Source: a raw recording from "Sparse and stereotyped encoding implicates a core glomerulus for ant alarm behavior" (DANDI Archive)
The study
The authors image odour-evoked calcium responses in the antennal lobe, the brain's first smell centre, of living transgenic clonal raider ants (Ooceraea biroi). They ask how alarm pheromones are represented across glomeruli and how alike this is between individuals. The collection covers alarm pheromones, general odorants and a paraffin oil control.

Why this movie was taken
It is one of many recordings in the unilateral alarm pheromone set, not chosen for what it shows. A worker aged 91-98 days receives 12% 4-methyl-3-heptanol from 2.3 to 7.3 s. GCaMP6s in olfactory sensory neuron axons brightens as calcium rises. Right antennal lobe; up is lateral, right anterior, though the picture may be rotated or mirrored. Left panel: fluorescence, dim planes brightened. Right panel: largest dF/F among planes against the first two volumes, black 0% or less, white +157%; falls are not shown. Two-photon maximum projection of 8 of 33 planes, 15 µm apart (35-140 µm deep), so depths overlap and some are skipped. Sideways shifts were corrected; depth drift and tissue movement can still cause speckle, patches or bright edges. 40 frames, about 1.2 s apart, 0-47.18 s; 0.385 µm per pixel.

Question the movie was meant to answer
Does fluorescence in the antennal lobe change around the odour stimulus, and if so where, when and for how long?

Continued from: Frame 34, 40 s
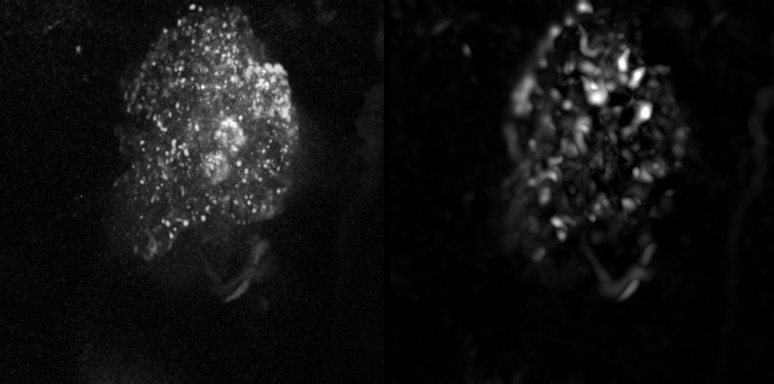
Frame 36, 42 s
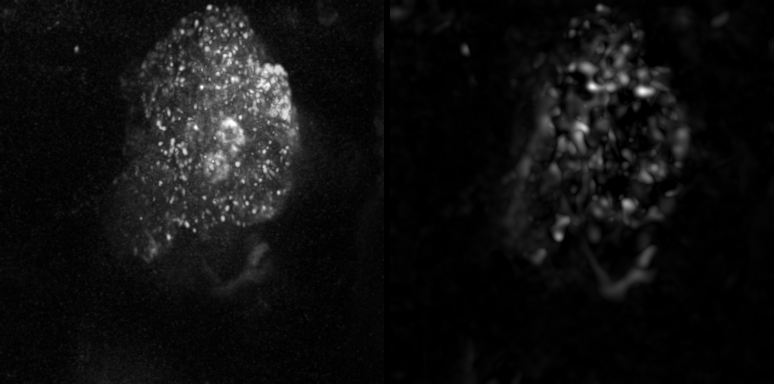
The lobe holds its outward position for one volume, then swings back, and the strongest signal ends with that move about 35 s after the alarm pheromone stopped. At 41 s the brightest lateral patches keep their shapes and adjoining dark gaps, as during the holds at 26.6 and 32.7 s.

By 42 s those patches and the bright rim beside them disappear together, leaving smaller spots in slightly different places. The smooth oblique band returns on the side opposite the edge lobule, the neuropil margin draws in there and the faint band beyond the lobule vanishes. Calcium clearance could dim terminals this quickly but would not move the margin or the outside band, so displacement probably dominates again.

The candidate patch on the lobule's side survives, dimmer than at 9 to 14 s, but so does an elongated patch nearer the middle of the lobe that was not raised alongside it through the 10.9 and 15.7 s swings. Persistence alone therefore no longer singles out one site: the lobe has drifted from its early positions, and lasting displacement could now hold up several patches. What still sets the candidate apart is its rise at 8.5 s with the anatomy matched.

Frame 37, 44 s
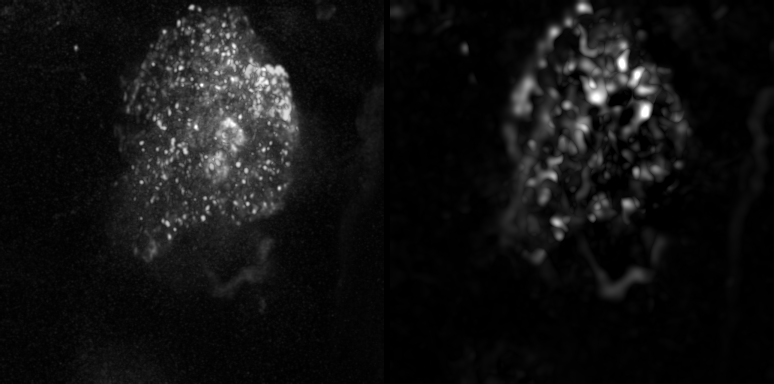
The lobe swings outward again, and its strongest dF/F patches return within one volume, about 36 s after the alarm pheromone ended. The brightest lie in the lateral half beside sharp dark gaps, as expected when bright puncta shift from their baseline positions. The neuropil margin opposite the edge lobule moves outward and gains a bright, broken rim, while much of the smooth oblique band breaks into patches. The central ring blurs, the medial strand bends from a V into an irregular curve and the faint band beyond the lobule returns. Firing in sensory axons could add to the patches but would not move these outside structures.

This surge follows the one at 40 s by about 3.6 s, so the swings are now both more frequent and less regular than my earlier 6 s estimate. The elongated patch near the middle and a pair near the medial end keep their places while neighbours change. Persistence at these sites, which became steady only late, fits uneven movement or lasting displacement better than an odour response.

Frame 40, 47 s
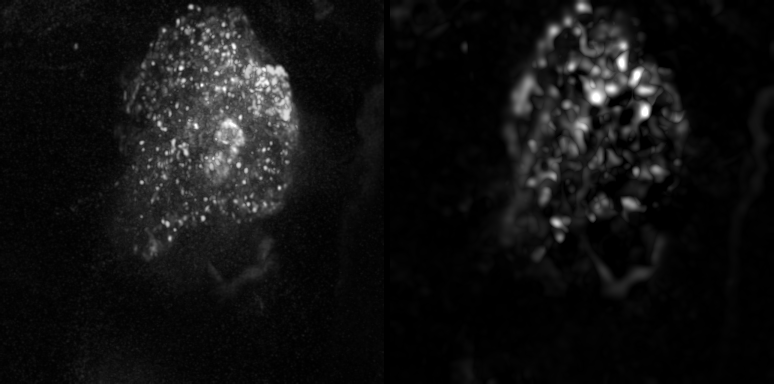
The lobe stays in its displaced position to the end of the recording, and the strong dF/F patches stay with it, nearly 40 s after the alarm pheromone ended. Over about 3.6 s, longer than the earlier one-volume holds, the brightest lateral patches keep their shapes and adjoining dark gaps, the edge lobule stays wide and the faint band beyond it remains. Steady calcium in the sensory terminals could look similar, but tissue held off its baseline position explains the gaps and the outside band too. Smaller movement continues: the central ring sharpens again and the medial strand thins from a curve to a V, so depths probably still shift unevenly.

Across the movie, fluorescence changes repeatedly, but the strongest rises come long after the odour and track the anatomy. One compact site on the lobule's side is the exception: it rose at about 8.5 s beyond what it showed in matched tissue positions before, stayed raised for some 20 s and has since dimmed in the fluorescence, so it probably contains a responding glomerulus. Other modest or brief responses, or falls in calcium, could still be hidden, so the absence of other clear sites does not show that the pheromone failed to activate their neurons.

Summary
Olfactory sensory neurons carry odour signals from the antenna to glomeruli in the antennal lobe. There, spikes let calcium into their axon terminals and GCaMP6s brightens. In this movie tissue movement dominates that signal. A mottled rise of about 16% was present at 0 s and the lobe changed shape by 1.2 s, both before the odour. During the odour (2.3-7.3 s) a similar rise of about 22% spread through the neuropil, then largely faded by 6 s, before offset. Comparable rises returned near 8 and 13 s. Much stronger patches surged at about 19, 25, 31, 38, 40 and 44 s, and the last stayed until the recording ended.

The central ring, edge lobule or neuropil margin usually changed shape in the same volume. So did a strand and a faint band outside the lobe, which calcium in sensory terminals should not move. The brain therefore probably shifted in depth, unevenly, perhaps through muscle or haemolymph pumping. Against this background one compact, glomerulus-sized site on the lobule's side brightened at about 8.5 s more than its position explains. It is probably a sparse odour response.

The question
Fluorescence does change around the odour, but most of the change follows movement. The lateral rise at 2.4 s and the broad rise at 3.6 to 4.8 s are poor response candidates: they resemble the clean-air volume at 0 s, recur later with the same anatomy, and come earlier than responses are typically detected in such recordings (PMC11265976).

The best candidate is the compact site on the lobule's side. It brightens between 7.3 and 8.5 s, about 5 to 6 s after the valve opens, and is 20 to 30% brighter at 8.5 to 14.5 s than in matched positions at 0 and 4.8 s, while its surroundings are not. It drops when the lobe swings at 10.9 and 15.7 s, is still raised at 20.6 and 27.8 s in positions close to that at 0 s, and dims later. A steadier recording of the same ant with this odour brightens at the same place and time. A weaker second candidate lies beside the ring's rounded neighbour. A sparse pattern agrees with earlier work, in which only a few of about 500 glomeruli answer alarm pheromones (PMC11265976). I am fairly confident of the site's rise, less so of its exact size and duration. Other responses, or falls, could be hidden.

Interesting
1. The lobe's swings seem to change over time. They came about every 5 s until 19 s, strong surges were roughly 6 s apart from 19 to 38 s, then they came closer together, and the last displacement persisted. This could reflect drifting muscle or haemolymph pumping, or arousal. I am fairly sure of the movement, but unsure of the rhythm because sampling is slow. Faster imaging with muscle recordings, and paraffin oil trials, could test it.

2. A large central structure often appears as a bright ring around a dim core, as at 38 s. Sensory axons may terminate mainly in its outer layer, leaving other neurites inside. In another recording of this ant, a large glomerulus responding to 4-methyl-3-hexanol also brightened as a ring. I am moderately sure of the shape and unsure of its cause. Finely spaced stacks with synaptic and projection-neuron labels could tell.

3. The candidate site's signal seems to outlast the 5 s odour by 20 s or so. Lingering odour, slow calcium clearance or long firing could do this, and lasting displacement may add to it late in the movie, when several other patches also persist. Adding a calcium-insensitive red marker to the same axons, and repeating the odour, would separate these.

